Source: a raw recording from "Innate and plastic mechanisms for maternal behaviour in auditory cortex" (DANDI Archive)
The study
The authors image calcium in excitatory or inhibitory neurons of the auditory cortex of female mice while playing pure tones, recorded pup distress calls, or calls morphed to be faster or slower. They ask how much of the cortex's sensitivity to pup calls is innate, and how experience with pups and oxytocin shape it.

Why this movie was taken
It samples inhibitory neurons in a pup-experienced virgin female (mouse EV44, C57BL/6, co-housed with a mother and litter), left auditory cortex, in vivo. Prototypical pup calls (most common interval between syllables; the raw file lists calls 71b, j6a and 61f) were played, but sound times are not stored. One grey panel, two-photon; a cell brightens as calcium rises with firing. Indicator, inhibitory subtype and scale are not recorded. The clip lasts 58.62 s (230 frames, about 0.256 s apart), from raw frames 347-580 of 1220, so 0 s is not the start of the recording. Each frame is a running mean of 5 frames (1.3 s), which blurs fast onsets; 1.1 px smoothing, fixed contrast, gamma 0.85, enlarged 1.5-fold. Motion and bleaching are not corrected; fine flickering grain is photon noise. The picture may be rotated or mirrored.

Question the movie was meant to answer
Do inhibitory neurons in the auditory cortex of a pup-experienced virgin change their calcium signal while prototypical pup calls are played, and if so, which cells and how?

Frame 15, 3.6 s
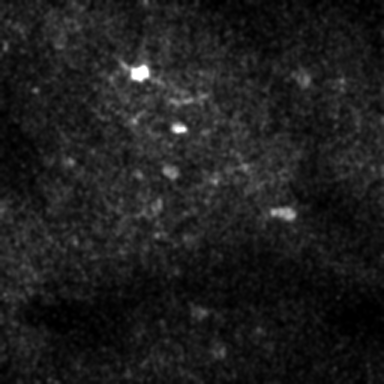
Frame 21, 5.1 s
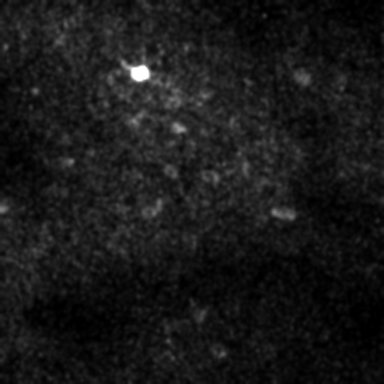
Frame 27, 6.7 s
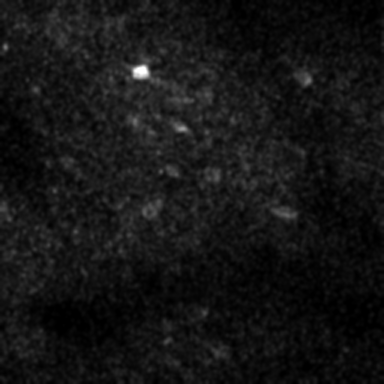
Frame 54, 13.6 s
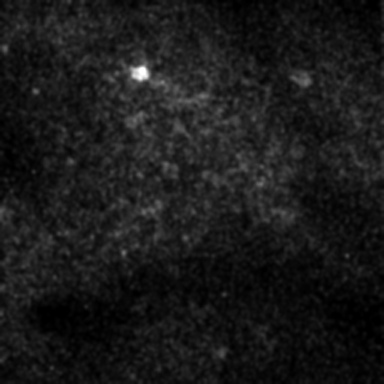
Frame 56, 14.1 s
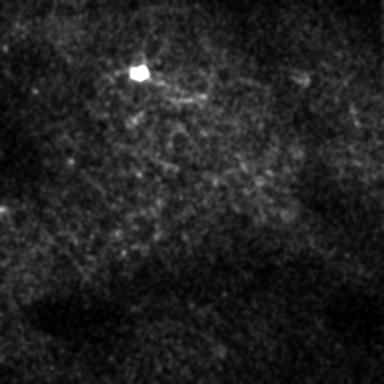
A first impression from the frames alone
Event strength runs strong, strong, weak, strong, strong, weak, which may reflect three calls played in rotation. Seen: the large soma saturates at events 1, 2, 4 and 5 (near 4, 14, 35 and 45 s) and is weaker at events 3 and 6 (near 24.6 and 55 s). The fine processes appear to follow the same order. Distinct curved or straight neurites stand out at 3.6, 14.8, 35.1 and 45.1 s, but only haze or spots appear in their place at 24.3 and 55.0 s. The notes record the varying strength but not this order. The background lists three calls (71b, j6a, 61f). Inference: if they rotate, one call may drive this cell and these fibres less, which would be call-specific tuning in an interneuron although all three calls share a prototypical rhythm. Caution: there are only two cycles, and two weak events among six fall three apart by chance about one time in five. Tissue drift near event 6, adaptation and brain state could also vary the strength.

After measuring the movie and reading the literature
Every third response is weaker, mainly in neuropil
In two recordings from one pup-experienced mouse, the auditory cortex brightens every 10 seconds and, in the background haze of fine processes, two of six flashes in each are weaker at the same every-third position, as a fixed rotation of three pup calls would give, but individual cell bodies do not show this reliably.

What cannot be tested comes first: there is no playback log, no sound file, and only six events from each recording. Rotation of three calls is therefore inferred, and which call is weak, or why, is unknown.

Fluorescence in the auditory cortex of mouse EV44 rises about every ten seconds. The six peaks are 40 raw frames apart, locked to the recording's own frame count, as a stimulus clock would give. The first reader's order is there. In the unclipped rim of the large soma, the curved neurite, the slanted profile and the field median, events three and six are the two weakest (4 of 4). It is mainly a field-wide signal: 236 of 576 tiles choose that pair, against 66 for the next. It is less secure than it looks: for the field median it holds in 27 of 36 measurement choices, and the pre-event baseline names events three and five instead. Six of 24 cells keep the pair after neuropil subtraction, where chance gives about 1.6.

The useful test was a second recording of the same mouse from a different field (image correlation 0.12). A rotation counted from the start of each recording predicts weak events at slots 8 and 11. In the field median they are there, in 36 of 36 measurement choices (34, 18, 37, 33, 13, 25 for slots 7-12). By counting, this is 1 in 15 by chance, or 1 in 75 for both recordings sharing any position. But the cell bodies do not follow: only 1 of 24 cells shows the pair after neuropil subtraction, and 12 of 24 are lower on average, which is chance. The claim is thus about neuropil in two fields of one animal, with the large soma and its neighbours an example in one of them.

Could processing have made it? The 5-frame mean is far shorter than the 40-frame spacing and treats all events alike, so it blurs onsets but cannot impose the order. Clipping hides the soma core, not the rim or neuropil. Registration removes small shifts; the large drift follows event six. The excerpt is a real limit: two cycles of about ten.

I hold a fixed rotation with one weaker call at 65%, chance variation at 25-30%. A quieter or poorly matched call is at least as likely as tuning. Spatial patterns do not separate the two stronger positions. Four other movies were not clearly locked and could not test it.

The source paper could not be read. Call-dependent strength is known in rat cortex (PMC4073926), while mouse A1 neurons responded similarly to all pup calls in another study (PMC5830453). What is left is a modest lead.

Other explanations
1. Chance grouping of arousal or trial-to-trial variation: about 25-30%. For: four weak events in one animal, amplitude also varies within a position (k10 above k13), the main movie's second weak event depends on the baseline. Against: same position in another recording.
2. The weak call is quieter, shorter or spectrally off this site: a cause within rotation, at least as likely as selective tuning; untestable without sounds. Field-wide neuropil weakness favours it over tuning of single cells.
3. Local neuropil or out-of-focus light spilling into cell masks: probable for most cells of rec_15980592, since the effect goes after neuropil subtraction; the main large-soma rim (0.43) drops more than the field (0.68), so it is not only spill there.
4. Drift, motion, focus: about 2%; registered, and weak events are not the moving ones (motion 0.26 and 0.08 px/frame against 0.06-0.22).
5. Clipping: rejected by unclipped rim and neuropil.
6. Adaptation or bleaching: rejected as main cause; responses recover after k11, and after k8 in the second movie.
7. Slow brain rhythm locked to recording start: under 5%.

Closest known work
Nearest: PMC4073926 (opened, passages): rat A1 single units respond to 2-3 of 8 USVs. Same: call-dependent response strength in auditory cortex. Differs: rat, male social calls, spikes, cell class and maternal state not addressed.
PMC5830453 (opened, passages): mouse A1 neurons respond similarly to all pup calls tested. Same: several pup calls compared. Differs: opposite result; targeted patch.
PMC3403242 (opened, whole abstract): spike-train distances between 18 pup calls and matched adult calls in virgins and mothers; putative excitatory units.
PMC8387235 (opened, passages): same co-housing model; no per-call tuning in passages read.
PMC13321355 (opened, passages): brain-wide cFos to pup calls; no call-by-call responses in passages read.
Left as new: only a possible inequality among three same-tempo pup calls in inhibitory-neuron neuropil of one experienced virgin.

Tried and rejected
Spatial pattern clustering by position: rank 3 of 15 (main) and 13 of 15 (second movie), a check. Relative-gain maps: strong positions 0.02, 0.06 and 0.01, 0.02; weak pair 0.19 and 0.13, which amplitude could cause. Latency and width: centroids 4.0-5.5 frames, no separable position effect.
Other movies: offset 0 ranks 5, 5, 21 and 36 of 40 in 15980598, 15980481, 15980478, 15980818. Read anyway, the weakest slot was position 2 in 15980478 and 15980818 and the strongest in 15980598 and 15980481; unlocked, so no evidence either way. Cells whose best offset is 0-2: main 6, 15980592 13, 15980598 5, 15980481 6, 15980478 1, 15980818 0, of 24 each (chance 1.8); the few locked cells of 15980598 and 15980481 do not weaken at position 2 (1.39, 0.93 of mean).
Main-movie fixed pre-event baseline for bright cells was distorted by spontaneous activity and clipping.

